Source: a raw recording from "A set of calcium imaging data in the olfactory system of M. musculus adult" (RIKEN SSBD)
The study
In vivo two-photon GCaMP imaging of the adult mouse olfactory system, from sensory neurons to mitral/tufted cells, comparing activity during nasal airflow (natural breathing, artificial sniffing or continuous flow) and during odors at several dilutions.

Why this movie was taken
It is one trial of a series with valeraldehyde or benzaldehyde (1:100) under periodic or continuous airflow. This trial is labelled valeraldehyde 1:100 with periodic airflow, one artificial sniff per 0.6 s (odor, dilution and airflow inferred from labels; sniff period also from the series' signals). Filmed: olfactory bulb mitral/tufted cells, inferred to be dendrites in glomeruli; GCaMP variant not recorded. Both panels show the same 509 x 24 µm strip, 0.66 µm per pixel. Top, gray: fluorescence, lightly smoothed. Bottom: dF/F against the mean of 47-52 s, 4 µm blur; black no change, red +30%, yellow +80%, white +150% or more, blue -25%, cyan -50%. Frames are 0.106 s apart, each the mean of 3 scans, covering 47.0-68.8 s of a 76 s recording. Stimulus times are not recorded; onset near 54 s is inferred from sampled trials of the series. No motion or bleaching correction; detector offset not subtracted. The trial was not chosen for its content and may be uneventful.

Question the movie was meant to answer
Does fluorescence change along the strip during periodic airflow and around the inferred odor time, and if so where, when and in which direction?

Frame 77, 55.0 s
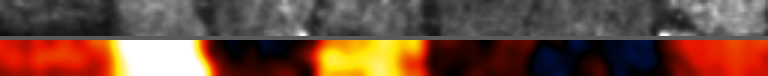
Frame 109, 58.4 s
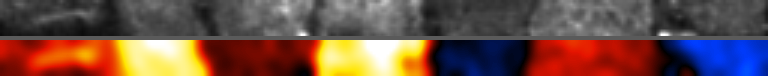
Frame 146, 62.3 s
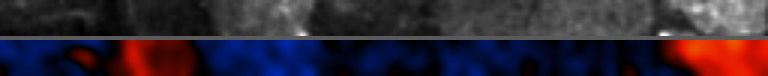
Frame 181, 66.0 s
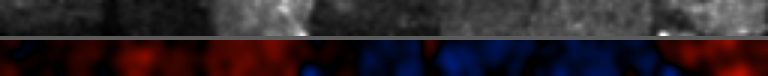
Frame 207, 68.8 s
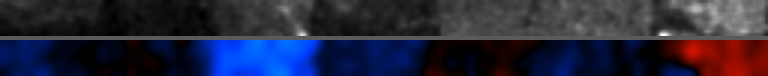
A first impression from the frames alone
A slow calcium tail stays concentrated in a thin edge process after the odor bursts stop. Seen: after a fast fall near 61 s, the kymograph shows a smooth residual of tens of percent that fades by about 65 s without clear sniff bands. The strip frames from 61.9 to 65.0 s place its strongest part along a narrow, steep process at the glomerulus's edge, while the rest is nearer baseline. The notes report it in a repeat trial too. Inference: this could be a single dendrite or juxtaglomerular neuron with prolonged firing, slow calcium extrusion, or more high-affinity indicator. Lack of sniff locking argues against ordinary airflow-paced sensory release as its main driver.

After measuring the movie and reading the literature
One thin bulb process outlasts its odor response
After an odor stops, most of one smell-processing cluster in a mouse's olfactory bulb returns close to rest within about a second and a half, but one hair-thin strand at its edge takes about four to five seconds, in four of four recordings with that odor, all of the same strand in apparently one animal.

What cannot be settled comes first: no recording here separates continued firing from slow calcium handling or a saturated indicator, and the cell was not identified. The finding concerns one process, in one field, apparently in one animal.

The observation holds. A glomerulus pools dendrites of many mitral and tufted cells sharing one receptor's input. The second glomerulus from the left follows the odor pulses and then shuts off near 61 s, but one thin slanted process at its edge does not. It is visible in plain gray frames. At 61.8-62.3 s it stands 18.9 units above baseline against 4.8 for the rest; at 63.7-64.4 s, 13.0 against 1.1; by 65-66 s, 2.2. A mask from this movie carried to the others finds it in 4 of 4 valeraldehyde trials, and in a blind scan the same line ranks first in 4 of 4. It is absent in 2 of 2 benzaldehyde trials, but these drove the glomerulus 4-5 times more weakly, so they test little.

Could processing have produced it? Blur widens the process and the average of three scans limits timing to 0.1 s, but neither can make a seconds-long local signal. The excess is in absolute intensity, lateral shift is at most 0.4 µm, and display clipping is absent in this glomerulus. Depth movement cannot be measured. The excerpt includes the return to baseline.

The interpretation is partly supported. No sniff rhythm was detected in the tail (0 of 4), yet clean air hardly paces this glomerulus anyway; that the tail occurs in 2 of 2 continuous-airflow trials is better evidence. A sigmoid beats an exponential in 4 of 4, but the curvature test passes in 3 of 4 after subtraction and only 2 of 4 on the raw ridge. A further test found, at the process, a sniff-independent component during odor of about the same size as the tail (4 of 4). That fits a signal held through the odor, but equally a saturated or slowly clearing indicator. At odor peaks no ridge exceeds its flank. I therefore put continued activity at about 0.5 and slow clearance, buffering or saturation at about 0.37.

The nearest paper opened, PMC6597857, reports M/T responses outlasting sensory input and diverse sister cells. Persistent mitral discharge after odor is cited by title in PMC8059884 but was not readable, and neither was the source paper. What remains new is the spatial contrast: one process carrying a seconds-long trace that the pooled rest of its glomerulus does not.

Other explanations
Slow calcium extrusion, strong buffering, or high or saturated indicator in one cell (including an unhealthy, overfilled one): unsaturated clearance fits the shape poorly in the two periodic trials and only somewhat worse in the two continuous ones; saturation or strong buffering would flatten the early decline and also give the sniff-independent component in odor. Not excluded; about 0.37.
Residual odorant or slow receptor offset: would raise the whole glomerulus, but the rest is at 4.8 units by 62 s and the fourth, other strong glomerulus near 0. About 0.04.
Sensory axon with prolonged release: M/T label expected, though only inferred. About 0.04.
Depth movement bringing a static process into focus after odor: would have to occur at odor offset in 4 of 4 trials and leave neighbouring structures unchanged; depth cannot be measured in a single plane. About 0.03.
Lateral shift of a static process: at most 0.4 µm, under 0.02.
Cell identity is a separate question: juxtaglomerular or superficial tufted rather than mitral fits any of the first two readings.
Dark-baseline dF/F artefact: excluded as cause; the excess is in absolute intensity.

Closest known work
Nearest paper opened: PMC6597857 (passages). Same: M/T calcium responses that outlast sensory input, sometimes beyond a 4-s interval, and diverse time courses among sister tufted cells of one glomerulus; it also proposes intrinsic bursts or external tufted drive. Differs: single inhalations and somata. Left as new: the tail confined to one thin process within one glomerulus after an odor train.
PMC8059884 (passages): glomerular glutamate that returns slowly to baseline after odor in some glomeruli; input, not one process. Its reference list gives Matsumoto et al. 2009, 'Odor-induced persistent discharge of mitral cells in the mouse olfactory bulb', by title the closest; not read.
PMC3761593 (odor afterimage) and PMC6772924 (long-lasting mitral depolarizations): not open, known by title only.
PMC4219419 (passages): slow rises and decays in mitral cells and glomerular interneurons; occasional mitral OFF responses; none in almost 1000 external tufted pairs.
PMC3578271 (passages): juxtaglomerular OFF cells, which rise at offset; here the raw signal only falls.
PMC3610170 (passages): glomerular offset responses with sniff bursts in awake mice.
PMC5719977 (passages): mitral responses over odor backgrounds; only cites Patterson 2013.

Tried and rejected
Lateral drift: rejected, at most 0.2 native pixel.
Dark-baseline artefact: rejected with absolute differences.
Circular mask choice: rejected by the carried mask and the blind scan.
Display saturation: rejected; this glomerulus peaks at 142-187 of 255. This says nothing about indicator saturation.
OFF response: not supported; ridge minus flank rises after 61 s only because the flank falls.
Build-up over the odor train: inconsistent. Ridge minus flank was low or negative at the first one or two troughs in most trials, but the regression component was already present early.
Odor specificity: not testable.
Tail length by airflow mode (4.2, 4.6 against 3.7, 3.7 s): two trials each, confounded with trial order and field drift; not claimed.

